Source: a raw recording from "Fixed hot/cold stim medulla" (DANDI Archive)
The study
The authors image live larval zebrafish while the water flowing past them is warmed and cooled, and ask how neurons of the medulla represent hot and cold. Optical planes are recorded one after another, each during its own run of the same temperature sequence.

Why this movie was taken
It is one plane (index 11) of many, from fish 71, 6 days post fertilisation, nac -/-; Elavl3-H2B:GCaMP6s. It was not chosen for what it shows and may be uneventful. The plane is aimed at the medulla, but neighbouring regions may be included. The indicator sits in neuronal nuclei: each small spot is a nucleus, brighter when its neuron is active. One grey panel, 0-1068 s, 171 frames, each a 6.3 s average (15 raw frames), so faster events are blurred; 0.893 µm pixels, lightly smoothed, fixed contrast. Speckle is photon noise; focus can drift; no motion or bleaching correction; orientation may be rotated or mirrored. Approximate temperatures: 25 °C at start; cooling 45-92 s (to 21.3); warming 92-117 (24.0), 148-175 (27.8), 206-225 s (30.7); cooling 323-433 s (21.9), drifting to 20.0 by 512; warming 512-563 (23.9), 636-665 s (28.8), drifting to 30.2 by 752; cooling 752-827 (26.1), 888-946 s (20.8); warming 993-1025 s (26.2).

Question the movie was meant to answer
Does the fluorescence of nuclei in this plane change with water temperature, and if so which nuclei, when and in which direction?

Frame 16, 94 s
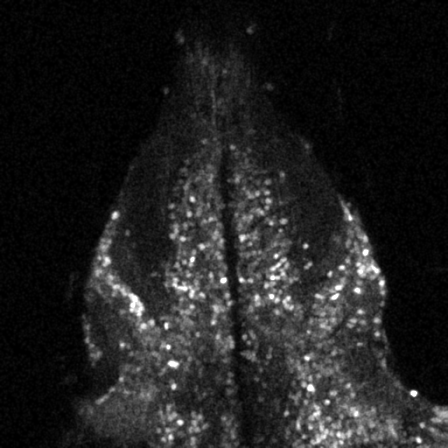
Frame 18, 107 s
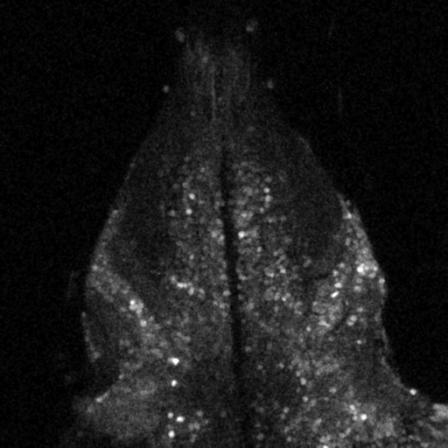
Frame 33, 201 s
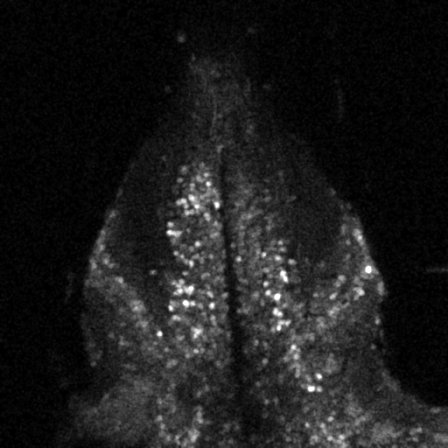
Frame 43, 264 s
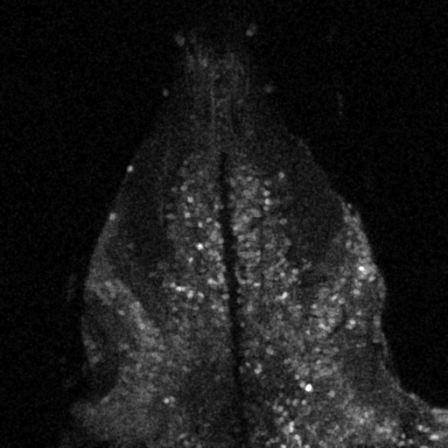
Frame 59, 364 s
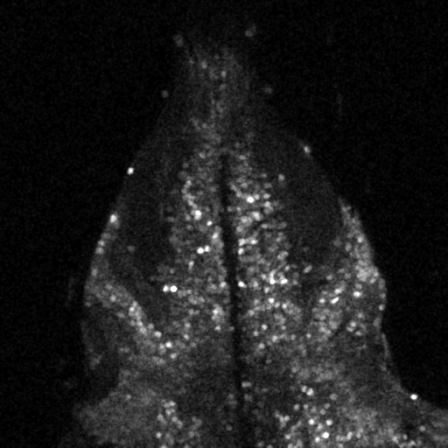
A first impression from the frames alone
A bilateral pair responds in four coolings at very different absolute temperatures, sometimes without a population surge. The pair lights up at about 82-88, 333-346, 785 and 936 s. Interpolating the approximate ramps gives onset temperatures from about 30 °C to about 21.5 °C, so no fixed cold threshold fits. The temperature drop before onset is small when starting hot (about 1-2 °C) and larger when starting near 25 °C (about 3-4 °C). At 333 s one member brightens alone, and at 792 s both stand out while many neighbours are dim, so they are not merely followers of surges. They fade in steady cold (502-515, 993 s). This suggests detection of a fall from an adapted level, with sensitivity set by thermal history. They also join the surge at 452 s in nearly steady water.

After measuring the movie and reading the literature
Two facing hindbrain neurons fire during cooling
In one larval zebrafish, two neurons facing each other across the hindbrain midline switched on in all four coolings, whether the water had fallen to about 29 °C or to about 21.5 °C, and were quiet at other times in equally cold water, although they mostly rise and fall with many other neurons.

The test that would settle the interpretation, tail recording with the same cooling, is not available, and a held-out comparison came out partly against a sensory reading: population activity predicts the pair much better than temperature does (R2 0.69 against about 0.3).

What is seen is narrower and solid. Two nuclei about 16 µm apart, on either side of the midline, brightened in four of four coolings. The left cell switched on at 82, 346, 786 and 936 s, near 22.1, 28.9, 28.4 and 21.5 °C; the right cell matched within one frame. Both are quiet and in focus at about 23.5 °C early in two ramps and at 20.2 °C after a long cold hold. Fixed-threshold and preferred-temperature models therefore fail on held-out segments (R2 about -0.4), while rate-of-cooling and fall-from-adapted-level models both reach about 0.3 and cannot be told apart. The smaller drop needed from hot water (1.7 °C against 2.7 to 3.7 °C) is true as measured, but rests on two ramps of each kind.

Several results weaken the claim. The pair follows the plane's mean activity (r 0.83), with 19 other nuclei above 0.7. The left cell also rises at 25-31 s, 603 s and 861-886 s without a cooling ramp, and both remain high at 949-980 s in almost steady 20.5 °C water. The right cell flickers before the second ramp. The mirror arrangement itself could be chance: random draws of as many nuclei give such a midline pair with P = 0.065. In favour of more than following bursts, the pair lights at 346 and 786-792 s when only 3-7% of nuclei are active, and is near baseline just after the 609 and 1056 s surges.

Could the processing have made it? Warming moves the tissue to another depth, so silence during most warming is untestable. Cooling onsets are not explained that way, because texture around each nucleus is preserved. Averaging over 6.3 s could hide brief swim-related bursts and limits the timing of onsets; it would not create responses in four ramps. Approximate temperature knots limit the onset temperatures.

None of five other movies shows the same pair, but none samples that depth in that fish. Nuclei rising in all four coolings do outnumber a flipped control in six of six movies, marginally in one. The nearest paper opened, PMC10310322, already reports zebrafish neurons tuned to falling temperature and to cold. What remains new is two facing hindbrain nuclei in one fish, an ordinary but real example of a known kind.

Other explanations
1. Arousal or swim-related network state that cooling raises (about 38%). For: r 0.83 with population, held-out R2 0.69, joins the 453 s burst and the 942-980 s high-activity period, Left rises at 25-31 and 603 s. Against: on at 786-792 s with 3-4% of nuclei active; near baseline just after the 609 s and 1056 s surges (0.06-0.08 at 616 s, -0.07 and 0.02 at 1062 s). The peak frames of those two surges are out of the reference depth and do not count. A cooling-specific motor state is not excluded; tail recording is the missing test and cannot be run here.
2. Depth displacement (about 5%). For: focus follows temperature. Against: texture preserved at all four onsets, nuclei seen dim in plane beforehand.
3. Fixed cold threshold (about 2%). Against: on at 28-29 °C, quiet in focus at about 23.5 and 20.2 °C; negative held-out R2.
4. Mechanical or flow change linked to cooling (about 5%). No flow record; 23-55 s latency argues against a simple switching response.
Separate point: the bilateral pairing may be chance. Among 282 nuclei, drawing the 31 cooling-responsive ones at random gives at least one such midline pair with P = 0.065.

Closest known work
PMC10310322 (opened, passages read) is nearest: eLife 2023, larval zebrafish, nuclear GCaMP6s, random temperature stimuli. Same: clusters for decreasing temperature on slow timescales (cluster 4, forebrain-enriched), acceleration (cluster 3) and absolute cold (cluster 12, hind- and midbrain), plus mixed thermosensory-behaviour neurons; notes heating-induced expansion. Differs: populations pooled over fish; the passages read show no midline pair and put the cooling-derivative cluster in the forebrain. Left as new: only the symmetric midline position of two hindbrain cooling-recruited nuclei, in one fish.
PMC12151342 (opened, passages read): zebrafish thermosensory-motor integration; no such cells in the passages seen.
PMC10624821 (abstract only): Drosophila ON transients independent of absolute temperature.
PMC10770330 (abstract only): C. elegans responses to rapid cooling.
PMC13121368 (opened, no match for cold/cooling/medulla). PMC5985529, PMC10849082, PMC7299501 not in the open collection.

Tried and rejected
A registration call failed and was rerun. A third midline nucleus at (241.5,240) is a different cell tracking absolute cold (r -0.81, bright at 484-522 s) and is a useful positive contrast. Rejected: that the pair is unique (rank depends on window); that left-right pairing is beyond chance (P = 0.065); that it responds only to cooling (rises at 25-31, 603, 861-886 s); that it is silent on warming (plane shifts); that Right cleanly leads at 333 s (flickers earlier). Sharing of the history-dependent onset by the ensemble could not be judged: only 5 nuclei met the four-ramp onset criterion and two of those are the pair. In-sample model fits were replaced by held-out ones.

